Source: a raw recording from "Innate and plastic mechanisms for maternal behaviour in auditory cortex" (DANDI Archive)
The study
Pups away from the nest emit ultrasonic distress calls, and virgin female mice can learn to retrieve them while co-housed with a mother and litter. The authors imaged excitatory or inhibitory neurons of female auditory cortex during tones, pup calls and calls morphed in tempo, to ask how much of the sensitivity to calls is innate and how experience and oxytocin shape it.

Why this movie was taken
It is one of many recordings made to compare responses across sounds, animals and experience. This C57BL/6 virgin was co-housed; the left auditory cortex was imaged in vivo by two-photon microscopy. One grey panel shows a calcium indicator (type not recorded) in excitatory neurons; a cell brightens as calcium rises with firing. Calls with changed inter-syllable interval were played; the session name includes 71b, listed as a prototype call, and numbers that probably denote morphs (unsure). Sound times are not stored, so no change can be tied to a sound. The clip covers 0 to 58.62 s in 230 frames (about 0.26 s apart), from raw frames 41-274 of 2020. It is a 5-frame running mean (1.3 s), smoothed, with fixed contrast and no motion or bleaching correction; brief events are blurred and grain is photon noise. Scale is not recorded; the view may be rotated or mirrored.

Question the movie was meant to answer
Do excitatory neurons change in brightness while tempo-morphed pup calls are played, and if so which, when and how often?

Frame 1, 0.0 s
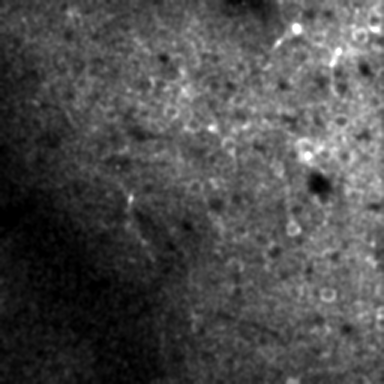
Excitatory neurons of auditory cortex fill this plane, their cell bodies embedded in a felt of dendrites and axons that also carries the calcium indicator. Many somata appear as thin rings because the indicator stays in the cytoplasm and out of the nucleus; one below the large dark gap sends up a tapering process, probably a pyramidal cell's dendrite. The small dark holes are probably unlabelled cells or capillaries, and the large one a blood vessel cut across. The dark flank probably reflects weak expression or shadowing by an overlying vessel, so silence there would mean little.

When such a neuron fires, voltage-gated channels admit calcium, and the indicator brightens quickly, then fades over roughly a second as calcium is cleared. Cortical excitatory neurons generally fire sparsely, so a call is likely to recruit only a few. The experiment asks whether cells in this co-housed virgin respond as syllable spacing is varied.

At present most somata barely exceed the neuropil, consistent with low firing. A few cells are intensely bright, including two with stout processes and one beside the vessel. One frame cannot separate firing from heavy expression or chronically high calcium; filled-looking somata often belong to the latter. Only later change can tell.

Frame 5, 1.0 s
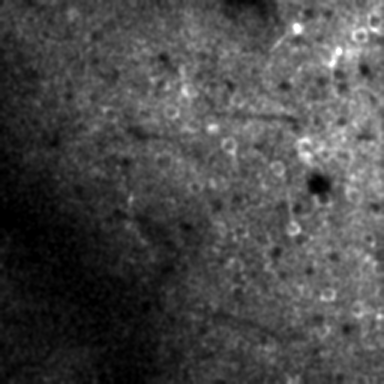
The cortex is probably coming down from a shared calcium rise that was under way when the clip opened, though a small change of depth could add to it. Over the second the neuropil dims by a few per cent, the stout process of the upper bright neuron and a thin neurite in the dim flank fade together, and that neuron's soma dims more slowly. Thin processes have more membrane for their volume and usually clear calcium faster than a soma, which would give this order.

The evidence for movement is weak. The small dark holes left by unlabelled cells and capillaries keep their depth, and the large vessel hardly shifts sideways; only part of the long capillary above it becomes slightly clearer. A real change of focus should blur or reshape many holes and rings.

The compact bright spot beside the vessel also dims while its ring-shaped neighbour persists, so it may be clearing calcium too, or may be a process leaving focus. The start of the rise was not seen, so no response can be timed. Most ringed somata show no clear change.

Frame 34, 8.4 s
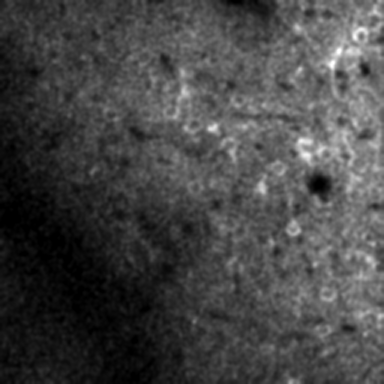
One small excitatory neuron probably fires near the end of this interval: a tapered, filled-looking cell beside the large vessel brightens to a peak at 8.4 s, about 60% above its usual level, and was barely visible at 7.2 s. Calcium entering with a short burst would do this. The tissue around it gives no sign of a depth change, because the neighbouring ringed soma, the holes and the neuropil texture match those of other moments as closely as photon noise allows. Its decay is still to come, and would complete the case.

The bright upper soma dims over about seven seconds after its process disappears, and keeps dimming after the surrounding tissue has become steady at about 2 s. Slow calcium clearance, or a slow indicator in a heavily labelled cell, therefore explains it better than loss of focus. The spot beside the vessel brightens again from about 4 s and stays brighter, also without a matching change around it, so renewed activity is possible there. Most other somata show no convincing transient.

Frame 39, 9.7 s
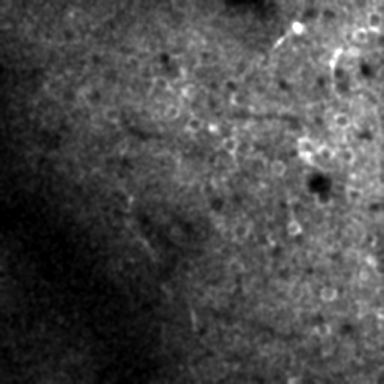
Several excitatory neurons and much of the neuropil probably become active together. The upper bright soma and its stout process brighten between 9.0 and 9.7 s, thin neurites light up far away in the dim flank, and the neuropil climbs by a few per cent. The dark holes between the cells keep their contrast, and almost everything that changes gets brighter, so a shared calcium rise explains this better than a new focal plane. The tissue also slips sideways by less than a pixel, so the animal may have moved slightly, and a small depth change is not excluded.

A neuron in the bright region above the large vessel gives a cleaner sign of firing. Its dark nucleus is already in the plane at 8.4-9.0 s with almost no rim, and by 9.7 s a bright cytoplasmic ring surrounds it. Calcium filling the cytoplasm of a cell already in focus would look like this.

The tapered cell beside the vessel fades by about 9.2 s, before most of the wider change, so it shows the quick decay expected of a short burst.

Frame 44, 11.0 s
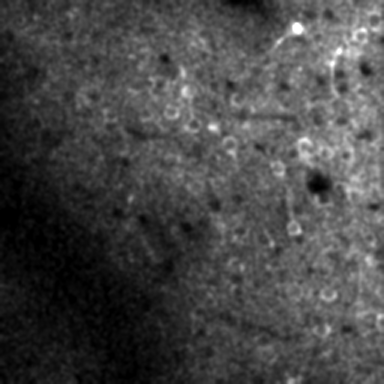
The shared activity peaks and begins to clear. The upper bright neuron is brightest near 10.5 s and its soma stays intense to 11.0 s while the far part of its process fades, the order expected if a thin process clears calcium faster than the soma. Neurites in the dim flank fade with that process, and the neuropil falls back from its peak near 10.3 s.

The ringed neuron above the vessel loses its bright rim mainly between 10.2 and 10.5 s and leaves its dark centre in place. Because the nucleus remains in the plane, falling calcium in the cytoplasm is the simpler explanation, and its rise and fall within about a second and a half suit a short burst stretched by the running mean.

The ringed soma beside the vessel becomes somewhat clearer from 10.5 s, but this change is little larger than photon noise. The holes and capillaries stay as they were, so no large depth shift accompanies the decline, although a slight movement remains possible.

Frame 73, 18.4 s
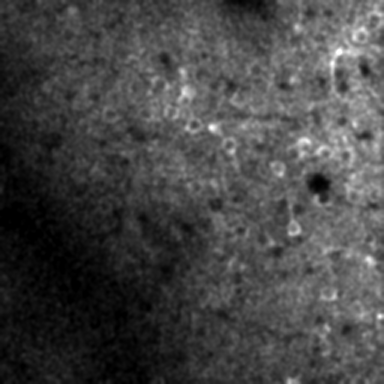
The upper bright neuron slowly clears calcium after the shared activity, while the rest of the cortex holds still. Its process is lost first, then its soma dims over several seconds until only a faint dot remains at 18.4 s. The wider pattern seen near 10.3 s has gone by about 12 s, so most of this dimming takes place in a steady plane, and focus explains it poorly. A decay this long could mean a strong burst, a slow indicator, or poor calcium handling in a heavily labelled cell.

The small tapered cell beside the large vessel probably fires again. It emerges at about 15.9 s, with a thin dendrite reaching toward the ringed soma, and is absent at 14.8 and 17.2 s. Its neighbours and the tissue around it do not change, and it lies where the cell of 8.4 s was, so a second brief burst in the same neuron fits best. The pyramidal-like cell, the curved neurite and most ringed somata hold steady, so few neurons are recruited.

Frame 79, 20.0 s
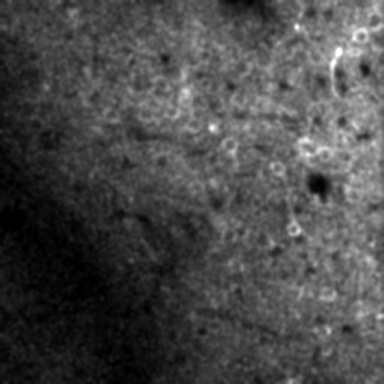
A second field-wide rise is beginning: the neuropil and thin neurites brighten from about 19.3 s, much as they did before 10 s, and the upper bright soma starts to recover at 20.0 s. A shared calcium rise in dendrites and axons would do this. A slight movement of the cortex may accompany it, but the evidence is weak. One capillary segment beside the compact bright spot becomes somewhat clearer, whereas the long upper and lower capillaries stay within their usual noise.

The ringed neuron next to the compact spot loses much of its rim between about 18.9 and 19.5 s. Falling calcium or defocus could each dim it, and brightening neuropil around it would also hide a weak rim. The pyramidal-like cell keeps its soma and dendrite without a clear change, and the curved neurite is steady. No single neuron shows a convincing transient here, so what changes first is the neuropil rather than identifiable somata.

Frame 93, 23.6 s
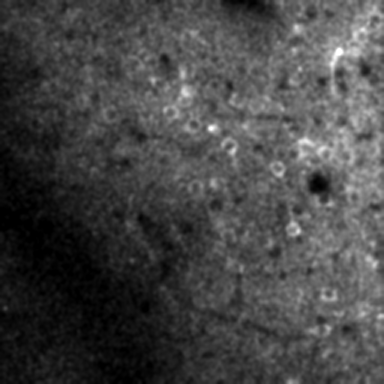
The shared rise comes to a peak and passes. The upper neuron and its process brighten by 20.5 s, peak near 21 s and fade by 22.3 s, with the soma lagging behind its process. The dim-flank neurite emerges alongside, and the neuropil climbs about 3% above its average. The pattern is the one seen at the start and near 10.3 s, and again the dark holes keep their depth, so recurrent activity in the same set of neurites is more likely than a return to one focal depth. A small movement could still contribute.

Once the tissue is steady again, the small tapered cell beside the vessel brightens weakly near 22.5 s and fades by 23.6 s, probably a third and smaller event in that neuron.

The ringed soma beside it also strengthens between 22.3 and 23.6 s, by less than half. This is only a few times its usual noise, so modest firing is possible but uncertain. The other ringed somata, including the one next to the compact spot, change no more than photon noise would make them.

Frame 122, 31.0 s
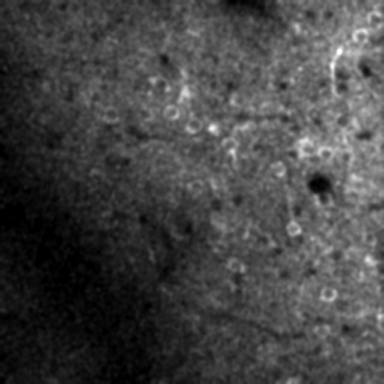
Individual neurons and processes probably fire one after another while the cortex stays still. At 25.3-27.1 s, peaking near 26.4 s, a short bright process flanks the curved neurite on both sides and then disappears. Nothing else in the field changes with it, so it is probably a dendrite or axon carrying a calcium transient across the neurite.

A soma in the dim flank, previously lost in the neuropil, becomes a ring with a dark nucleus from 27.1 s, doubles its brightness by 27.9 s and is gone by about 29 s. Calcium filling the cytoplasm in a short burst would suit this.

A compact spot joined by a short process to a ringed soma, away from the pyramidal-like cell, brightens by almost 90% at 28.7-30.5 s and peaks at 29.4 s. It could be an active dendrite or a bouton.

The capillaries, holes and most rings hold steady, so these isolated events are not explained by focus. The pyramidal-like cell keeps its dendrite and shows no clear transient.

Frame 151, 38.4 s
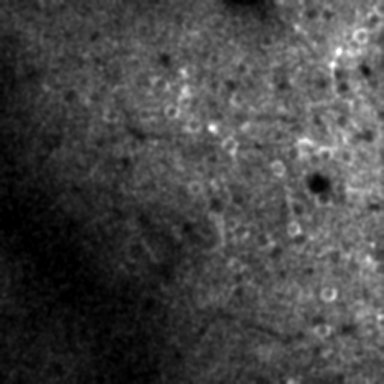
The dim-flank neuron fires again and much more strongly. Its dark nucleus is already in the plane by about 32-33 s with hardly any rim. A ring then brightens from 33.3 s to more than three times its resting level near 34.3 s, and fades by about 36 s. Calcium filling the cytoplasm around a nucleus already in focus, then being cleared, accounts for this far better than a soma entering the plane. The running mean stretches the course. It is the same soma that brightened near 28 s, so one neuron repeats while nearly all its neighbours stay quiet.

The small tapered cell beside the large vessel probably fires too: its soma and thin dendrite brighten by about 60% near 36.9 s and are gone by 38.4 s. The pyramidal-like cell and the ringed soma next to it stay as they were.

The bright spot, curved neurite and most rings barely change, and the surrounding texture at 38.4 s is still that of earlier moments, so the plane has held. Whether a call drove either cell cannot be told.

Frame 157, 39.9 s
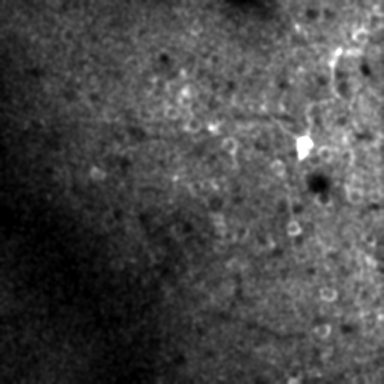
One excitatory neuron just above the large vessel fires a strong burst. Its partial rim, steady until 38.9 s, begins brightening at 39.2 s and becomes an almost solid, saturated soma by 39.7 s, with two thin processes emerging from it. Calcium entering through voltage-gated channels as spikes invade soma and dendrites would explain this pattern. The running mean stretches the onset, and saturation hides the peak. The apparently filled nucleus could reflect nuclear calcium or out-of-focus glow.

The cortex holds still as this happens. The texture around the cell matches that of the preceding half minute as closely as any ordinary moment, the tissue does not slip sideways, and the capillary above and the neighbouring rim keep their usual contrast. A very bright cell moving into focus is therefore unlikely.

One process appears to meet the curved neurite, although they may only cross. A small patch in the dim flank brightens by about a third from 39.4 s, on the same schedule, so a second, weaker cell may be active with it.

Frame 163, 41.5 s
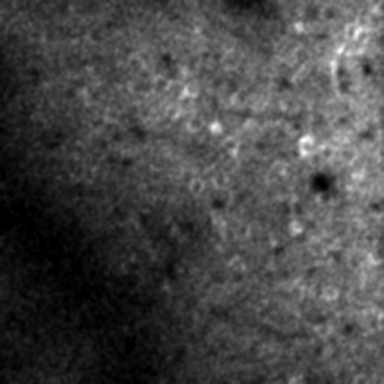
The neuron just above the vessel clears its calcium after the burst. Its soma stays saturated to 40.4 s, then dims over about a second to an open rim around a dark nucleus, so the nucleus had been masked by saturation or glow. Both thin processes fade before the soma settles, as expected where a small volume is cleared by a large membrane. The dim-flank patch disappears with the peak.

Most of this decay comes before any movement: about three quarters of the saturated area is gone by 41.0 s, while the tissue around the cell still matches its earlier appearance. The decline therefore belongs to the neuron, and firing is the best explanation for the whole event.

The cortex then starts to move. From about 41.2 s the tissue slides sideways and several rings and the ringed soma beside the vessel break up by 41.5 s, so changes from here on mix calcium with resectioning. Breathing, posture or a startle could each cause such a shift. Most other neurons show no transient.

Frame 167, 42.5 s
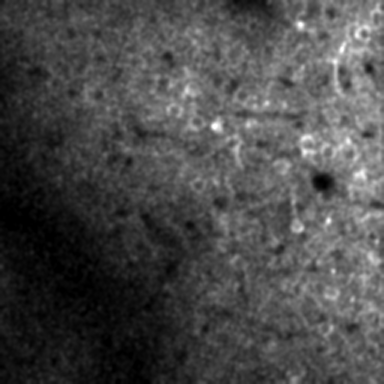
The cortex has slid sideways by about a quarter of a soma's width by 42.2 s and probably changes depth as well, so the cells that sharpen here are mostly being resectioned rather than firing together. Between 41.7 and 42.2 s, two neurons beside the recently bright cell, one in the bright corner and others farther away resolve into rings. The capillary above darkens and becomes continuous, and the pyramidal-like cell regains its dendrite as its soma opens into a ring. Less smearing by the running mean, once movement slows, probably contributes.

The neuron above the vessel dims only slightly more and keeps its open rim and dark nucleus, now back near the brightness it had before its burst. Its failure to saturate while its neighbours are sharply focused is consistent with an earlier calcium rise. The ringed soma beside the vessel regains its outline as the tissue settles. A compact spot below the vessel, emerging from 42.0 s, could be a process or a small calcium event.

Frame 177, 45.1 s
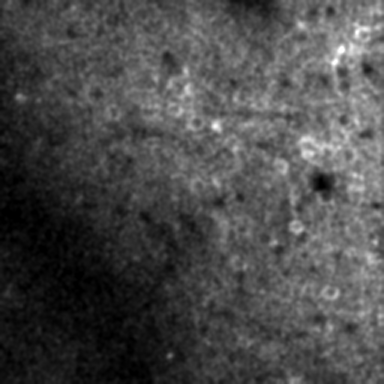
The cortex probably keeps drifting through the focal plane, so the depth reached at 42.5 s was only a brief stop and most neurons change by resectioning. The short process beside the compact bright spot fades by 43.8 s, as do the bright profile beside the large vessel and the compact spot below it. Their joint loss makes that spot more likely a neurite leaving focus than a calcium event. By 45.1 s the upper bright soma and the capillary have also faded, while the pyramidal-like cell and another neuron farther below show clearer rings.

The neuron just above the vessel is again the best firing candidate. The lower part of its rim brightens by 43.8 s, stays bright to 44.5 s and weakens by 45.1 s, which would suit a smaller burst. However, a thin process running from it past the vessel appears and disappears with the rim, so a passing dendrite or tilted section is equally possible. Two small spots emerging far apart in the dim flank by 44.5-45.1 s also favour sectioning.

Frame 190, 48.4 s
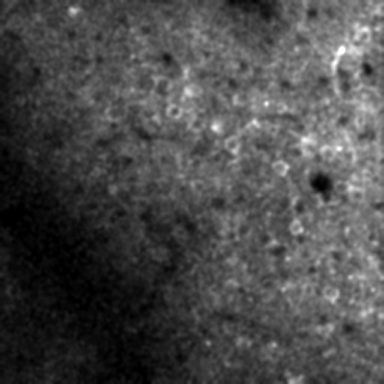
The cortex probably shifts to a new depth around 46-47 s and largely stays there, so neurons change in a step rather than flashing and decaying. The curved neurite becomes a continuous strand by 46.6 s. Below and beside the compact bright spot, a soma opens into a ring with a dark nucleus from 46.1 s and keeps it to 48.4 s, while small points and an angled process emerge above it by 47.4 s and also persist. The capillary meanwhile loses much of its length, which calcium cannot explain.

The neuron just above the large vessel shows a fuller ring at 46.1 s, then keeps its bright upper cap while its lower rim fades. This uneven loss suits resectioning and weakens its 43.8 s rise as a burst.

The two dim-flank spots vanish about a second apart, so their shared origin is less certain than I implied. A soma near the upper margin brightens from 47.9 s; firing and focus remain open until its decay is seen.

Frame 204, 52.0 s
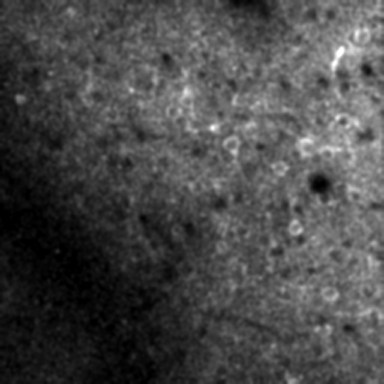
One excitatory neuron in the bright region above the large vessel probably fires a burst. Its dark nucleus is already in the plane at 48.4-50.7 s with almost no rim. A bright ring, about 50% brighter than before, surrounds it by 51.5 s, and by 52.0 s the ring is slightly weaker and less even. Calcium filling the cytoplasm around a nucleus already in focus would look like this. It is the soma that showed a ring around the same nucleus near 9.7 s, so the cell repeats. The tissue around it at 51.5 s closely matches that at 48 s, which argues against a passing depth change.

Earlier in the interval many small points brighten across the bright half of the field, peaking near 49-50 s as the neuropil rises by several per cent, and most fade by 51 s. They could be boutons or dendrites active together. Because the cortex had moved shortly before, fine processes drifting into the plane may contribute. The upper-margin soma fades over several seconds and remains unresolved.

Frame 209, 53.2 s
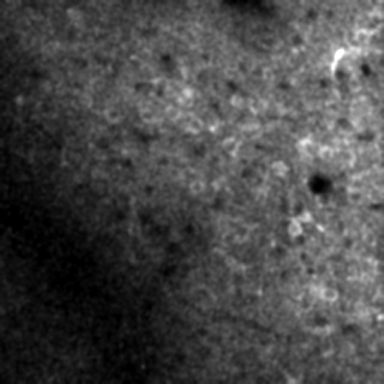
The neuron above the large vessel clears its calcium. Its ring is weak by 52.5 s and gone by 52.7 s, but its dark nucleus stays sharply in place. Only the cytoplasm loses signal, so the cell did not simply leave the plane. With the rise from about 50.9 s, this gives a brief event of the shape expected from a short burst smoothed by the running mean.

The cortex does shift around 52.2-52.7 s, so some caution remains. A minority of dark holes elsewhere fill in, the ringed soma beside the vessel loses its nucleus, and the upper capillary weakens.

A compact patch and a short streak emerge beside the pyramidal-like cell at 53.0 s and strengthen by 53.2 s, while that cell's own rim barely changes. They look like an active neuron and its process. Another patch begins beside a ringed soma farther below at almost the same moment. Two nearby neurons may be starting to fire together, or the shift may have brought both into view; their decay will help to tell.

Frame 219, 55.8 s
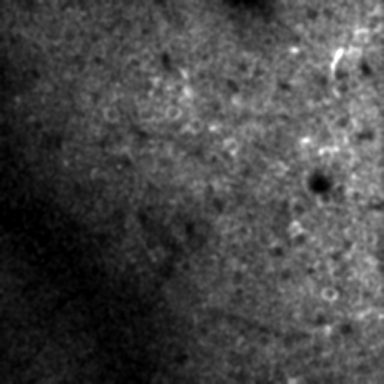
Two excitatory neurons below the large vessel probably fire a burst together. The cell beside the pyramidal-like neuron rises about 80% with its short process, and the one beside the lower ringed soma about 65%. Both peak near 54.0 s and are almost gone by 54.8 s. The small tapered cell beside the vessel brightens weakly on the same schedule, and a small profile between the pair does so too.

The depth of the cortex does not follow them. The surrounding tissue looks the same at 53.8 s, when they are bright, as at 55.8 s, when they are dark, so the plane reached after the shift near 52.5 s has persisted through their rise and decay. Shared input or a local connection could make such neighbours active together, and calcium clearing in step simply reflects their common timing.

By 55.8 s these cells are quiet again. A compact spot emerges near the curved neurite, probably the upper bright soma becoming visible, and slight changes in the rings and capillaries show that the tissue is not perfectly still.

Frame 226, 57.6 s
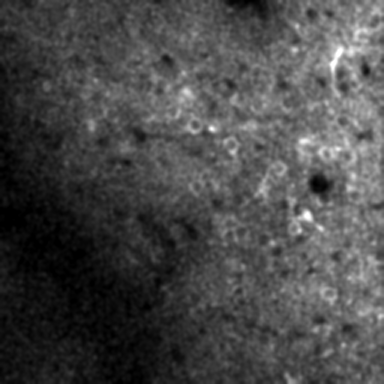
The neuron beside the pyramidal-like cell fires again. Its soma and streak reappear from 57.1 s and are intense by 57.6 s, while the small tapered cell beside the large vessel brightens next to its ringed neighbour and sends a thin dendrite toward it. A compact cell in the dim flank also begins to rise at about 57.4 s. Several neurons far apart are therefore starting to fill with calcium within half a second.

The plane has not gone anywhere to bring them back. Around them the tissue at 57.5 s matches that at 55.8 s, when they were dark, as well as that at 53.8 s, when two of them were bright. One depth with cells both off and on is what firing predicts, and what a return to a special depth does not.

The pyramidal-like cell keeps its outline and dendrite, and the soma next to the compact bright spot shows a clear ring. Why these particular neurons repeat is unknown; shared input, movement or a sound could each drive them.

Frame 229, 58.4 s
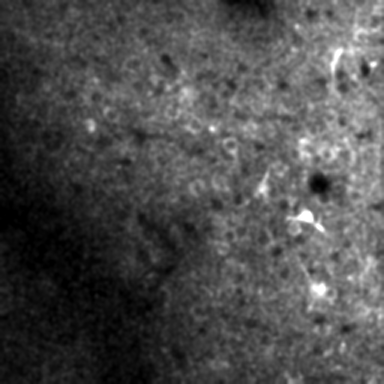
At least five excitatory neurons now brighten together, the widest recruitment of separate somata in the movie. The neuron beside the pyramidal-like cell becomes saturated, with processes on both sides. The one beside the lower ringed soma rises from about 57.6 s and is intense by 58.4 s, with a thin process leading away. The small tapered cell beside the large vessel becomes a bright soma with its own dendrite. A compact cell in the dim flank, far from the vessel, and a small profile in the bright corner light up as well.

The neuropil also rises by several per cent, so dendrites and axons are probably active along with the somata. The onsets are staggered over about a second, as they would be if neurons joined a spreading or shared input at different times. The cells are scattered over much of the field while most rings and the large vessel stay in place, which a change of depth explains poorly, although slight movement adds to the dimmer rings and weaker lower capillary. No sound time is known, so the trigger cannot be named.

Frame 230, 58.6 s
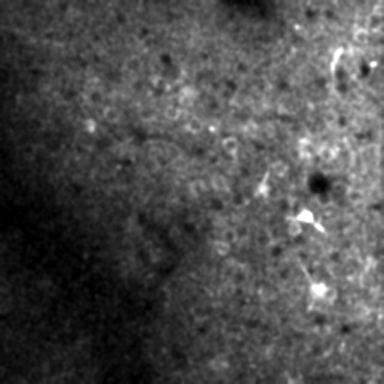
The two intensely bright neurons below the large vessel hold their signal as the clip ends, so the decay of this second burst is not seen. The upper one keeps its saturated soma and both processes, and the lower one is slightly broader with thin processes on opposite sides. The tapered cell beside the vessel, the compact cell in the dim flank and the profile in the bright corner also stay bright. Successive averages share most of their raw frames, so this steadiness over one frame says little.

The pair had gone dark in the same plane a few seconds earlier, so their brightness reflects present calcium rather than permanently heavy expression. Saturation hides any further rise, and their filled nuclei may be glow or nuclear calcium.

Across the clip most ringed neurons stay steady, while a small set fires brief bursts, several of them more than once: the dim-flank soma near 28 and 34 s, the tapered cell, the ringed neuron above the vessel, and this pair. None can be tied to a call.

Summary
Excitatory neurons admit calcium when they spike and then clear it, so their indicator should brighten quickly and fade over about a second. Over 58.6 s most neurons here keep a steady cytoplasmic ring and dark nucleus, but a small set fires brief bursts. The tissue holds nearly still for the first 41 s: dark holes and capillaries keep their contrast within photon noise while single cells brighten and fade. From about 41.2 to 45 s the cortex slides by about a quarter of a soma's width and changes depth, and it shifts again near 52.5 s, so small changes in those periods are ambiguous.

A soma in the dim flank doubles near 28 s and more than triples near 34 s around a nucleus already in the plane. A neuron above the vessel saturates at 39.7-40.4 s and clears before the tissue moves. Three times, at the start and near 10.3 and 20.8 s, neuropil, thin neurites and one bright upper neuron brighten together, probably shared activity with perhaps slight movement.

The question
Yes, some neurons change brightness, and several do so more than once. The best cases are the dim-flank soma (27.9 and 34.3 s), the neuron above the vessel (39.2-41 s), a ringed neuron nearby (9.7 and 51.5 s), a small tapered cell (8.4, 15.9 and 36.9 s, weakly near 22.5 and 54 s, and at the end) and a pair below the vessel (54.0 s and from 57.1 s). The pair goes dark between its events without a matching depth change. A spot near 29.4 s and a process near 26.4 s are probably dendrites or axons. At the end at least five cells brighten together. Each event lasts about one to two and a half seconds after smoothing. Most neurons show none, so firing is sparse, as in other work where about 5% of auditory cortical cells in trained mice burst to a learned sound (PMC7459331). Without sound times, nothing shows whether calls or their tempo drove any of it.

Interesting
1. Two neighbours below the vessel fire together near 54 s and again from 57 s, when the tapered cell, a distant flank cell and a corner profile join them. They may share input. I am fairly confident of the firing, less of the link. Repeated recordings aligned to sounds, with movement recorded, would test whether the same group recurs.

2. The three shared rises, and the slide at 41 s, may follow movement or arousal, perhaps even reactions to sound. The rises leave the dark holes unchanged, so I favour calcium over focus, but a slight movement accompanies at least one. Recording face, breathing and running with a static second label would separate these.

3. The upper bright soma looks filled and dims over many seconds, long after its process and the neuropil have recovered. It may carry indicator in its nucleus; nucleus-filled cells respond abnormally in other work (PMC9699699). I am moderately confident that it differs from the ringed cells. Depth stacks, histology for nuclear indicator and comparison of its sound responses would test this.

